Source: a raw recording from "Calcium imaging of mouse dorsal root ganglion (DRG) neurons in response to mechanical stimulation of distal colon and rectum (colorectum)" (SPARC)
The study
Mouse colorectum, spinal nerves and attached T12 to S1 ganglia are kept ex vivo in 32–34°C Krebs solution. Ganglia are imaged while the colorectum is distended (15 and 60 mmHg), sheared by luminal flow (20–30 ml/min) or given chemicals, to characterise colorectal afferents and map them.

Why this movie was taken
One of many routine recordings, not chosen for its content and possibly uneventful. It shows the L6 ganglion of mouse 20200206 (female, 16.7 weeks, saline group); the stimulus, read from the file name, is mucosal shear. VGLUT2-Cre neurons express GCaMP6f (brighter when calcium rises); widefield. Top: fluorescence as deposited, reduced in size. Bottom: same field, aligned, each spot's rise over its baseline relative to its surroundings (black none, white 4%), lightly smoothed in space and time. It hides field-wide changes; focus shifts, movement or debris can light it up, and rings or crescents are probably dust. 175 frames, 0–34.8 s, one in 12 of 2100 kept, so brief events can be missed. Stimulus onset and scale are not recorded; the record's pixel size and frame rate do not fit this file.

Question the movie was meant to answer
Do any neurons in this ganglion change their calcium signal during the shear recording, and if so where and when?

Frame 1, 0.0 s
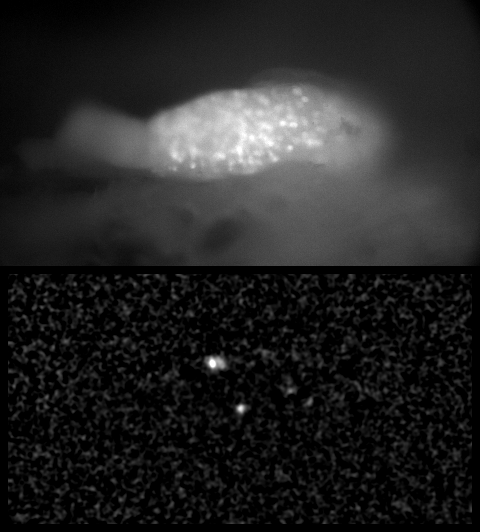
This L6 dorsal root ganglion holds the cell bodies of primary sensory neurons, each with one axon branch running out to peripheral tissue and the other into the spinal cord. Most serve other targets; usually only a small minority innervate the colorectum. When shear deforms a responsive ending in the gut wall, mechanically gated channels depolarise it, and spikes travel up the axon. If they invade the soma, voltage-gated calcium channels open and GCaMP6f brightens within a fraction of a second, then dims over roughly a second as calcium is cleared. The recording asks which somata do this during luminal flow.

Many VGLUT2-lineage somata crowd the ganglion, while the attached nerve or root is dimmer and shows no resolvable cell bodies. Resting brightness reflects indicator level and focus as well as calcium, so the brightest cells need not be active. Against their own baselines, a few sites are already raised: a strong one with a dimmer neighbour, perhaps two adjoining neurons, at the ganglion's margin, another in its middle, and two faint ones nearby among bright somata. These neurons are probably firing or recovering from earlier firing, but one frame cannot exclude drift or movement, nor link them to shear.

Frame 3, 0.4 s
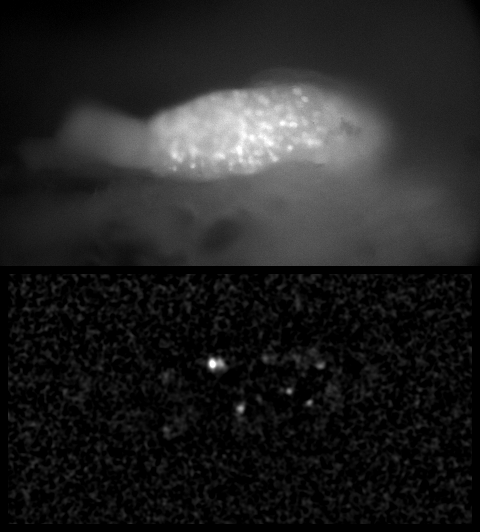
The strongly raised neuron at the ganglion's margin holds its calcium signal over these 0.4 s, and its dimmer neighbour changes little. Repeated spiking, or slow clearance after an earlier burst, could sustain the strong one; it is at the top of the display scale, so a small change there would be hidden. The soma in the middle of the ganglion already loses about a third of its signal, which fits calcium being pumped out after firing, although the opening frame is noisy.

The two faint sites among bright somata stand out more clearly, and another weak one emerges near the same margin, farther from the attached nerve or root, alongside diffuse patches. Such scattered, weak changes arising together more likely reflect a slight focus or tissue shift than separate neurons starting to fire, and lower background noise also makes faint spots easier to see. No neuron shows a clear, abrupt calcium onset, so nothing yet marks a response to shear.

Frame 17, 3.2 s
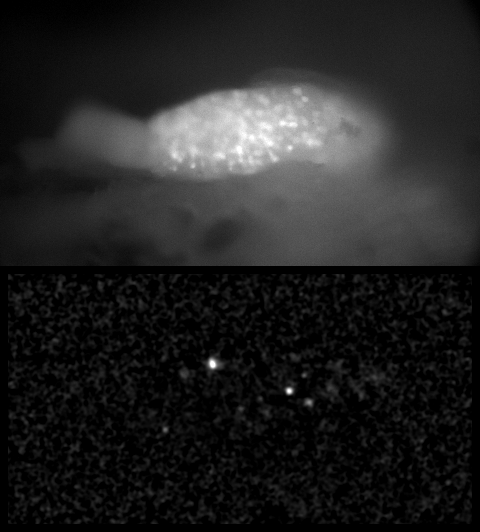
One neuron among the bright somata builds up calcium over these 2.8 s while two others lose theirs. The rising cell, one of the two faint sites, brightens mostly between about 0.8 and 1.8 s and then stays high, with small fluctuations. A single spike would give a faster rise and a prompt fall, so ongoing firing that adds calcium faster than pumps remove it probably explains this. The cell's fixed position and the steadiness of the other faint site weaken my earlier view that both reflected a shared focus shift, though local movement remains possible.

The middle soma falls in steps: it rebounds near 1.2 s, nears background by about 2.2 s and returns weakly near 2.8 s, as if a few further spikes interrupted clearance. The dimmer neighbour of the strong marginal neuron also fades, while the strong one remains at the display ceiling; this divergence supports two separate cells, although spilled light could contribute. The weak site farther along the margin disappears. These asynchronous changes look more like individual activity than a common response, and nothing in them marks the start of shear.

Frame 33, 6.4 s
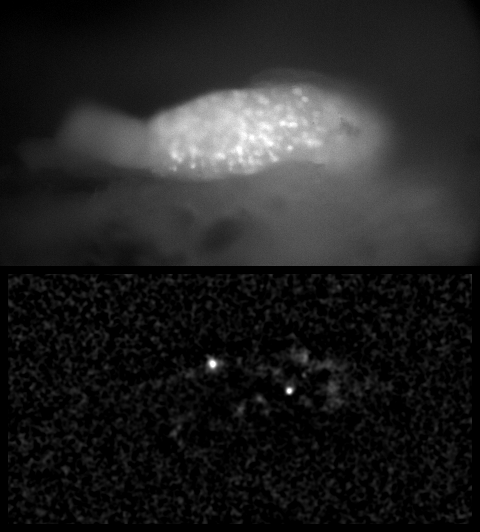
Two neurons keep their calcium high through this interval while a third returns toward baseline. The marginal neuron and the one that rose earlier among the bright somata stay compact, fixed and near the display ceiling. GCaMP6f in these somata usually returns to baseline within 1–2 s after a spike (PMC6513768), so repeated spiking probably keeps calcium entering. Any modulation could be hidden at the ceiling. The middle soma brightens again to about half the ceiling near 4.0 s and is lost by 5.0 s, a short run of spikes. The other faint site beside the risen cell holds until about 3.8 s, then fades unevenly and is barely distinguishable by 6.4 s, fitting calcium removal as firing stops.

At 6.4 s many parts of the ganglion brighten together for the first time. The half along the strong cell's margin, on the side away from the attached nerve or root, gains about 1% between two frames, and a site on that margin begins to stand out. The nerve or root does not change and the ganglion does not measurably move. This looks like afferents, some out of focus, starting to fire together; tissue beside the ganglion dims slightly from about 6.0 s, so the shear flow may just have begun.

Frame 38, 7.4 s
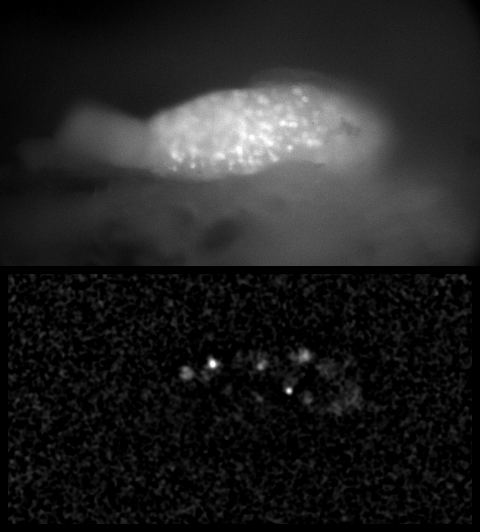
Several afferents now load calcium nearly together, the best candidate so far for a response to shear. Three soma-like signals rise along the strong cell's margin: the one farthest from the attached nerve or root first, mostly between 6.2 and 6.8 s, then one between it and the strong cell, and one on the strong cell's nerve side by about 7.0 s. This last is a different cell from the earlier dimmer neighbour, which lay on the other side. Around them the same half and the far end of the ganglion brighten by 1–2% by 6.8 s and then ease, probably light from responding neurons out of focus.

The nerve or root stays flat and the rises do not follow the tissue's edges as a shift would, so calcium is likelier than movement, though a slight tilt cannot be excluded. The timing also fits: tissue beside the ganglion dims at 6.0–6.6 s, and in five other shear or distension recordings of this ganglion the same region first brightens 5–7 s in. Flow pulling on mucosal endings probably recruits these cells. The two persistent neurons were raised beforehand, so flow did not start their activity.

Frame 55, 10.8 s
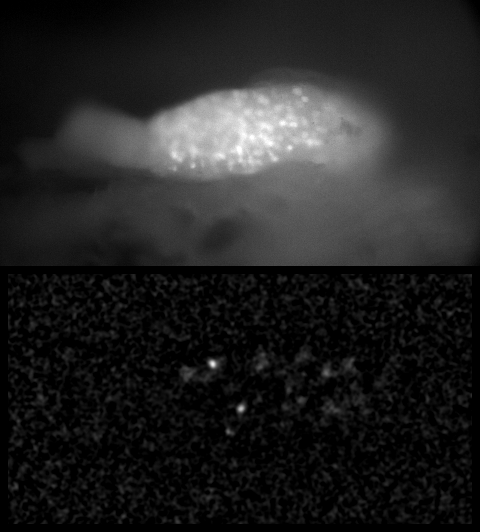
The middle soma reloads with calcium and gives the clearest single-cell rise so far. It lies slightly toward the margin opposite the strong cell, at the site already raised at the start. Its compact signal emerges near 8.0 s, peaks around 9.2 s, dips by 10.0 s and rebounds to stay raised at 10.8 s. Repeated runs of spikes would explain this, each arriving before the last load is cleared.

The neuron that rose earlier among the bright somata does the opposite. It is still bright at 8.0 s, loses much of its signal by 9.2 s and is barely visible by 10.8 s, as expected when firing slows or stops. Opposite changes in two fixed somata are hard to explain by one focus shift.

The marginal signals that rose together peak between about 7.8 and 8.4 s and then fade gradually and unevenly, while the diffuse brightening around them subsides. This fits afferents that fire most as flow begins and then slow down, although slow drift could add to the fade. The strong marginal neuron begins to slip below the display ceiling by 10.8 s. The middle soma's renewed activity comes later than the shared rise and resembles its earlier bouts, so it need not be driven by shear.

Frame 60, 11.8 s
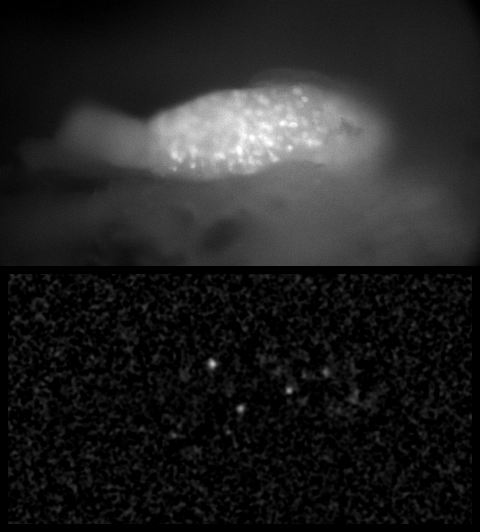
The neuron that rose early among the bright somata regains calcium, at the same site where it had almost faded. Barely above background at 10.8 s, it strengthens in small steps until about 11.6 s and then holds. That slow build-up suggests several spikes adding calcium faster than it is cleared, rather than one spike. Because it lies among bright somata, a slight focus change could contribute.

The neuron toward the opposite margin, by contrast, stays bright until about 11.2 s and then dims, so its firing has probably slowed. The strong marginal neuron drops further below the display ceiling, a clear sign that its calcium is falling, although it remains well raised.

The weak signal beside it toward the nerve or root fades along with several diffuse patches. These belonged to the shared rise, so their common fade fits the end of that response, although drift could also dim them together. Activity in the compact cells still looks staggered, with no second collective onset.

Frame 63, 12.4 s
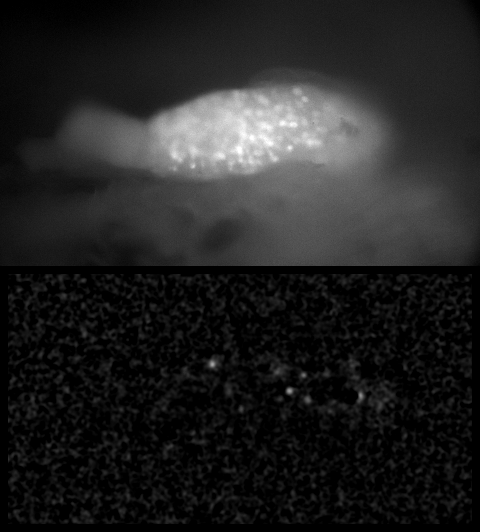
The neuron toward the opposite margin is now clearing its calcium: its signal falls steeply by 12.0 s and is only a faint trace by 12.4 s. This drop is much faster than its earlier sagging plateau and close to the pace expected of GCaMP6f when spikes stop, so firing probably sustained the plateau and has now ended. The strong marginal neuron also dims further but remains clearly raised, while the early-rising neuron holds its renewed signal, so these cells are not following one common time course.

Two weaker compact spots flank the early-rising neuron. One, toward the strong cell's margin, stands out by 12.0–12.2 s and then eases slightly; the other, at the faint site that had faded earlier, strengthens from 12.2 to 12.4 s. They could be neighbouring somata beginning to fire. However, the weak signal farthest along the margin fades, and a crescent appears beside a dark round spot near the ganglion's far end, suggesting local movement or debris. Their persistence will decide this; no new shear-linked recruitment is established.

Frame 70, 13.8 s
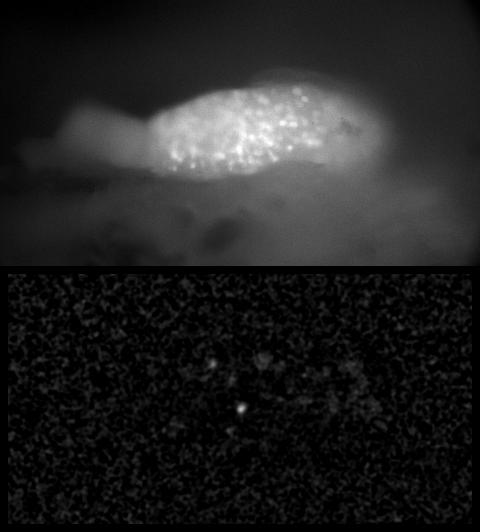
The neuron toward the opposite margin apparently fires again. Its last faint trace is lost by 12.8 s, then a compact signal returns at that site by 13.2 s and climbs to about 70% of the display ceiling by 13.8 s. A renewed run of spikes probably reloads the soma with calcium faster than pumps clear it. Repeated rises at one fixed site suggest repeated bursts, although ongoing or irregular discharge is equally compatible with spontaneous activity or with shear. A weaker spot closer to the opposite margin appears at 13.4 s and persists faintly, too little to call a second cell.

The early-rising neuron fades from 12.6 s and is lost by 13.2 s, together with its two flanking spots and the crescent. That shared loss, amid broad patches that come and go, weakens my reading of the flanking spots as firing neurons and means a small movement or focus change may have shaped all three signals. The strong marginal neuron keeps dimming slowly while the other cell rises, so their calcium remains independent.

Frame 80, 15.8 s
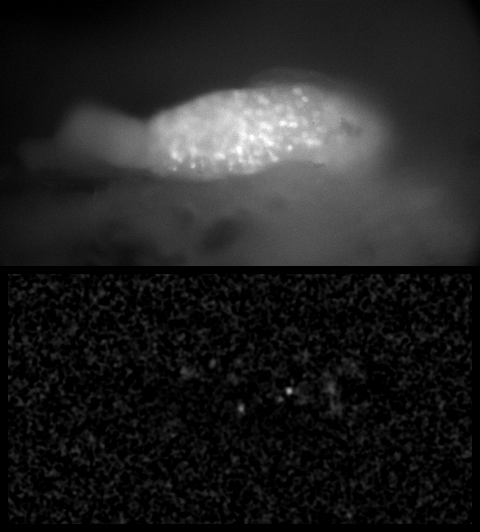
The neuron toward the opposite margin keeps discharging in bouts: its calcium falls from 13.8 to about 14.4 s, rebounds by 15.2–15.4 s, then dims again by 15.8 s. Each rebound probably marks spikes arriving before the pumps have cleared the previous load. The strong marginal neuron meanwhile sinks to about a quarter of the display ceiling by 15.2 s, so its long active period is drawing to a close. It has lost signal steadily for several seconds, far slower than the 1–2 s in which GCaMP6f usually recovers in these somata (PMC6513768), so its firing probably wanes gradually.

The early-rising neuron reappears at 15.2 s and climbs steeply to 15.8 s, a fairly clear onset. Two spots flanking it had risen together at 14.2 s and largely faded by 14.8 s, before it brightened. This separate timing makes real firing more likely than I allowed, although the paired flanking spots and shifting diffuse patches still suggest some movement. The activity remains staggered, with no new collective rise.

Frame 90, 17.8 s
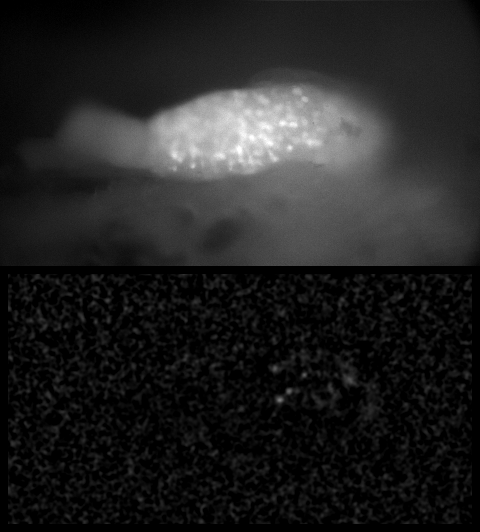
The neuron toward the opposite margin keeps cycling: its calcium drops to near background by 16.4 s, rebuilds to a new peak around 17.2 s, and is almost gone by 17.8 s. With earlier peaks near 13.8 and 15.3 s, this looks like repeated short bursts or even single spikes, mostly cleared before the next. They could be spontaneous or driven by the gut, but periodic movement is not excluded.

The early-rising neuron loses most of its signal by 16.2 s, just as a spot beside it toward the opposite margin and the nerve or root brightens; that spot then persists to 17.8 s. This quick exchange could be two adjacent neurons with separate firing, but a small shift would also produce it. The flanking spot toward the strong cell's margin returns by about 17.2 s and the early-rising neuron by 17.8 s, when a further compact spot also appears nearer that margin. Because these weak rises cluster among shifting diffuse patches, I cannot call them shear recruitment.

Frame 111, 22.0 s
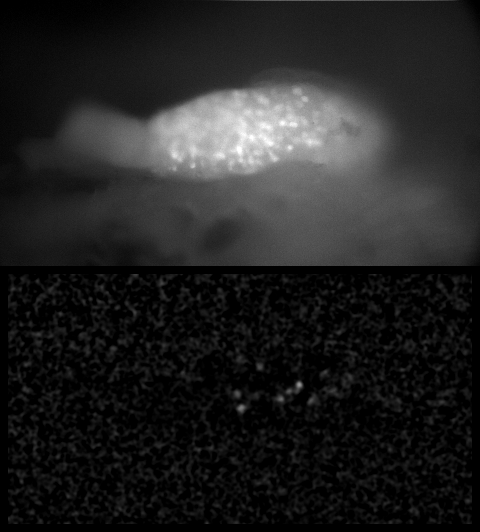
One soma within the cluster beside the early-rising neuron keeps its calcium raised across all 4.2 s. Its signal stays compact and nearly constant from 17.8 to 22.0 s, longer than GCaMP6f should take to dim after one burst, so continued spiking probably replenishes the calcium. The early-rising neuron itself is raised at 17.8–18.4 s, gives way to a site slightly farther from the nerve or root by 19.2 s, and returns weakly from 20.6 s. Adjoining neurons with separate firing could do this, but small shifts among these bright, crowded somata could mimic it.

By 22.0 s two more compact signals stand in the middle of the ganglion: one was seen at 21.2 s and more weakly at 20.0 s, and the other is the neuron toward the opposite margin firing again. The far end of the cluster brightens too. Several somata rising within about a second could reflect shared input from the gut, but the rise is smaller and less widespread than the one near 6.4–7.0 s. Broad patches beside the dark spot also change, so movement remains possible; whether the signals persist will help decide.

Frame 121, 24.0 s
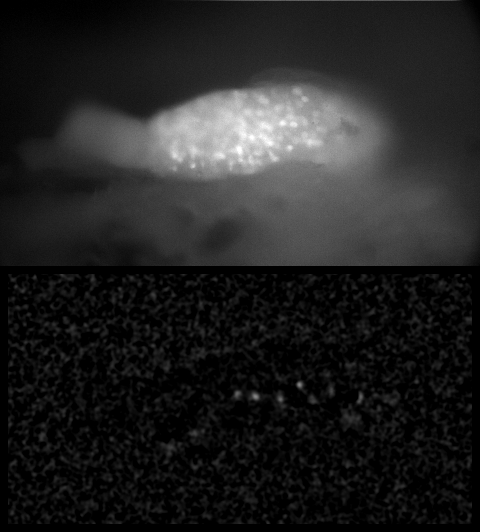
The apparent group response breaks up into separate time courses. Of the two middle somata raised at 22.0 s, the neuron toward the opposite margin peaks near 22.2 s, then dims and is nearly lost by 23.0 s, as expected when firing stops and calcium is cleared. The other fades by 22.4 s and recovers by 23.4 s, perhaps with renewed spikes. Between that recovering soma and the cluster, another compact signal appears at 23.0 s, strengthens by 23.4 s and holds to 24.0 s, consistent with a short run of spikes in a further neuron.

Within the cluster, the brightest soma climbs to near the display ceiling by 22.4–22.6 s, then partly dims but stays raised, so its firing has probably slowed without ending. Its neighbour toward the middle fluctuates weakly.

This turnover weakens my suggestion of shared recruitment at 22.0 s. At 24.0 s a crescent and diffuse patches appear toward the ganglion's far end, so movement may shape the weaker changes, and no new shear-locked response is established.

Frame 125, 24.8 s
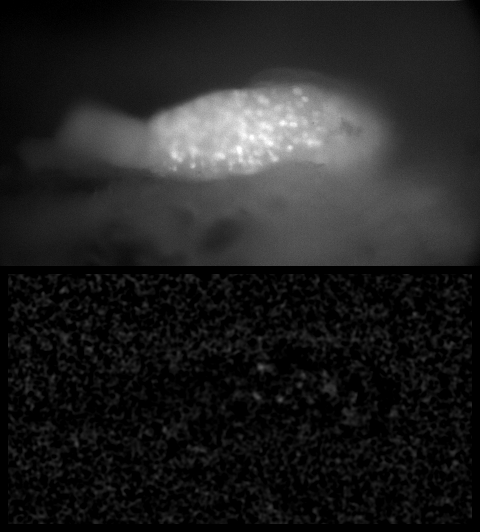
Several active neurons lose calcium together, while one site on the strong cell's margin gains it. Of the two compact signals in the middle of the ganglion, the one nearer the attached nerve or root fades to background by about 24.6 s; the other dims more slowly and remains weakly raised. The brightest soma of the cluster also drops markedly, mostly by 24.4 s, and its neighbour toward the middle weakens last. Such sub-second declines fit GCaMP6f reporting calcium clearance as firing slows or stops, but dimming at so many sites could also include a small shared focus change. The crescent disappears too, so it gives no sign of neuronal activity.

The rising site appears faintly at 24.6 s and strengthens by 24.8 s. It lies where one of the marginal signals rose near 7 s, between the strong cell and the ganglion's far end, so the same neuron has probably begun to fire again. Its opposite course suggests independent firing rather than a new collective response.

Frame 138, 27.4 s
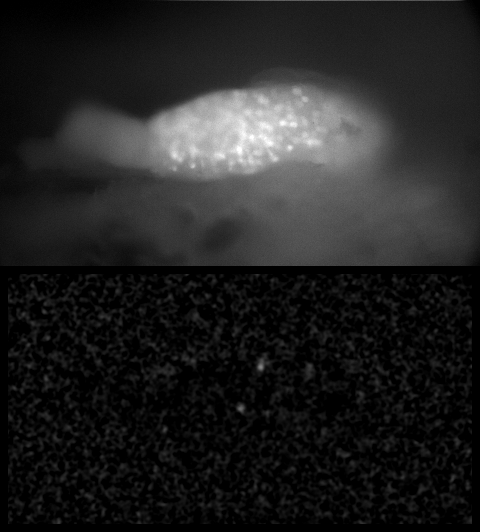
The neuron on the strong cell's margin is probably firing in bouts. Its calcium strengthens by 25.6 s, falls to a faint trace by about 26.6 s, then rises by 27.0 s and stays high at 27.4 s, as if a second run of spikes reloads the soma before it is fully cleared.

The neuron toward the opposite margin, silent since about 23 s, also returns: a compact signal appears at its site by 26.6 s, is lost at 27.0 s and is back at 27.4 s. The two cells alternate here, one bright while the other is dim, before both are raised together. Separate firing explains this more easily than a focus change that brightens the whole area, although a small shift among crowded somata could do it.

The two middle signals raised at 24.0 s fade by 25.6 s, completing their decline. The cluster's diffuse signals shift and largely fade, so the earlier activity there has not become a sustained response to shear.

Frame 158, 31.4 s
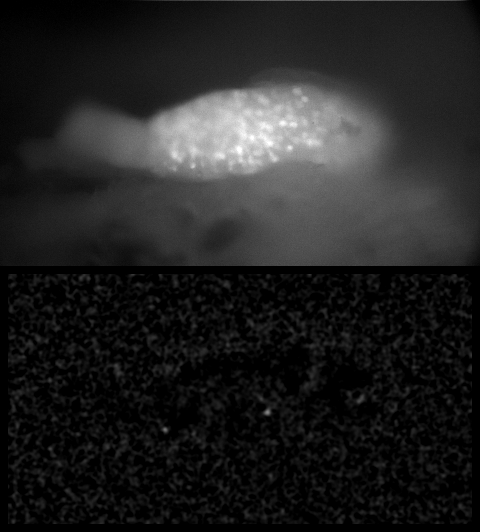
The neuron on the strong cell's margin stays raised until about 28.8 s, dims by 29.4 s and is near background by 30.0 s, as expected when firing stops and calcium is cleared. In the middle, the neuron toward the opposite margin fades by 28.8 s while a neighbour slightly farther from the nerve or root appears at 28.0 s. This neighbour peaks near 29.4 s, sinks to a weak signal, then strengthens again by 31.4 s, probably from two spike runs. On the opposite margin, close to the nerve or root, a compact site is raised at 29.4 s and again from 30.8 s.

Another site, farther from the nerve or root, condenses from a diffuse patch at 29.4 s and disappears by 30.8 s. From about 28.6 to 31 s the half of the ganglion along the strong cell's margin dims by about 1%, more than the other half, and tissue beside the ganglion brightens slightly around 28.4 s, reversing its earlier dimming. In two other shear recordings of this ganglion a larger reversal comes near 27 s, so flow may have stopped here and some afferents may be quieting. The returning crescent beside the dark spot shows that movement probably contributes.

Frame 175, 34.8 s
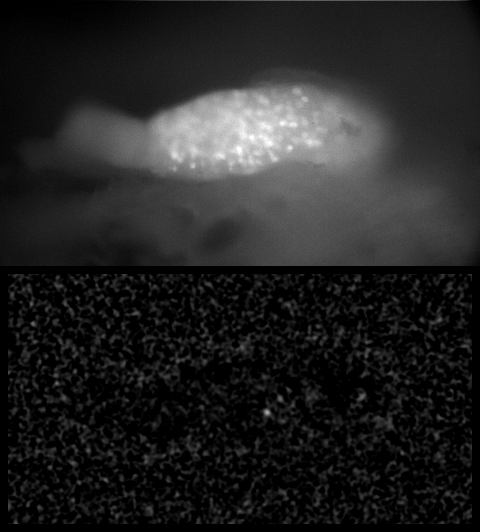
The middle soma clears its calcium and then reloads it. Its signal dims by 32.0 s and is almost lost by 32.6 s, then returns at the same site by 33.6 s and is strongest at 34.8 s. Spikes stopping and resuming would explain this, though background noise also rises in the last frame. The neuron toward the opposite margin returns briefly near 31.8 s. The site on that margin near the nerve or root fades by about 33 s. On the strong cell's margin, a diffuse patch at 32.6 s condenses into a compact spot by 33.6 s and vanishes by 34.2 s; a brief burst or a focus change fits equally well. A weak spot beside the middle soma at 34.8 s is too late to judge.

Over the recording, some somata very probably change their calcium. The strong marginal neuron, the early-rising one and the repeatedly active one were raised before any sign of flow, so shear did not start their activity. The group along the strong cell's margin that rose together at 6.4–7.0 s is the best candidate for a shear response, but without a recorded stimulus time this rests on indirect timing.

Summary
The L6 ganglion holds sensory neuron somata. When spikes from peripheral endings invade a soma, calcium enters and GCaMP6f brightens, usually recovering within 1–2 s (PMC6513768). Three somata are active before any sign of flow. The strong marginal neuron is high from 0.0 s, begins to slip around 8–10 s and sinks slowly, reaching background only near 20 s. One among the bright somata rises from about 0.8 s, stays high to 8.0 s, nearly fades by 10.8 s and returns several times at the same site. The middle soma, slightly toward the opposite margin, fires in bouts throughout, from 0.0 to 31.8 s.

At 6.4–7.0 s the half of the ganglion along the strong cell's margin brightens together by 1–2%, with three soma-like signals in it, then fades over several seconds. Later activity is scattered: a changing cluster from 17.8 to 24.8 s, one marginal cell from 24.6 to 29.4 s, and another middle soma from 28.0 s.

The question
Yes, several neurons change, and one group does so at a time that fits shear. At 6.4 s the group is just emerging, at 7.4 s three marginal sites are clear, and by 13.8 s they have largely faded. Tissue beside the ganglion dims at 6.0–6.6 s and recovers near 28.4 s. Two other shear recordings of this ganglion show larger shifts near 6 and 27 s, and in all five other recordings examined the same region first brightens 5–7 s in. Flow therefore probably ran from about 6 to 28 s. The nerve or root stayed flat and no displacement was measurable, so calcium is likelier than movement, but the stimulus time is inferred, not recorded. The strong, early-rising and middle somata were raised at 0.0 s, so shear did not start their activity.

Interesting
1. The marginal group rises within about 0.6 s and fades while flow probably continues, as rapidly adapting mucosal afferents might. I am fairly confident of the rise and moderately of its cause. Record flow onset with the images, repeat it, and test whether the same cells rise each time.

2. The middle soma's peaks are 1–2 s apart at first and often longer later, before and after the probable onset. Irregular spontaneous firing or gut movement could drive it. I am confident of the repeats, not of the cause. Analyse all 2100 frames, record gut motility, and compare before and after cutting the peripheral nerve.

3. The strong marginal neuron stays high for about 8 s, then declines over some 10 s, and its site is quiet in the five other recordings. Its firing may wane gradually, or it may clear calcium slowly. The time course is sure, the mechanism not. Record its spikes during imaging and test clearance after a set spike train.

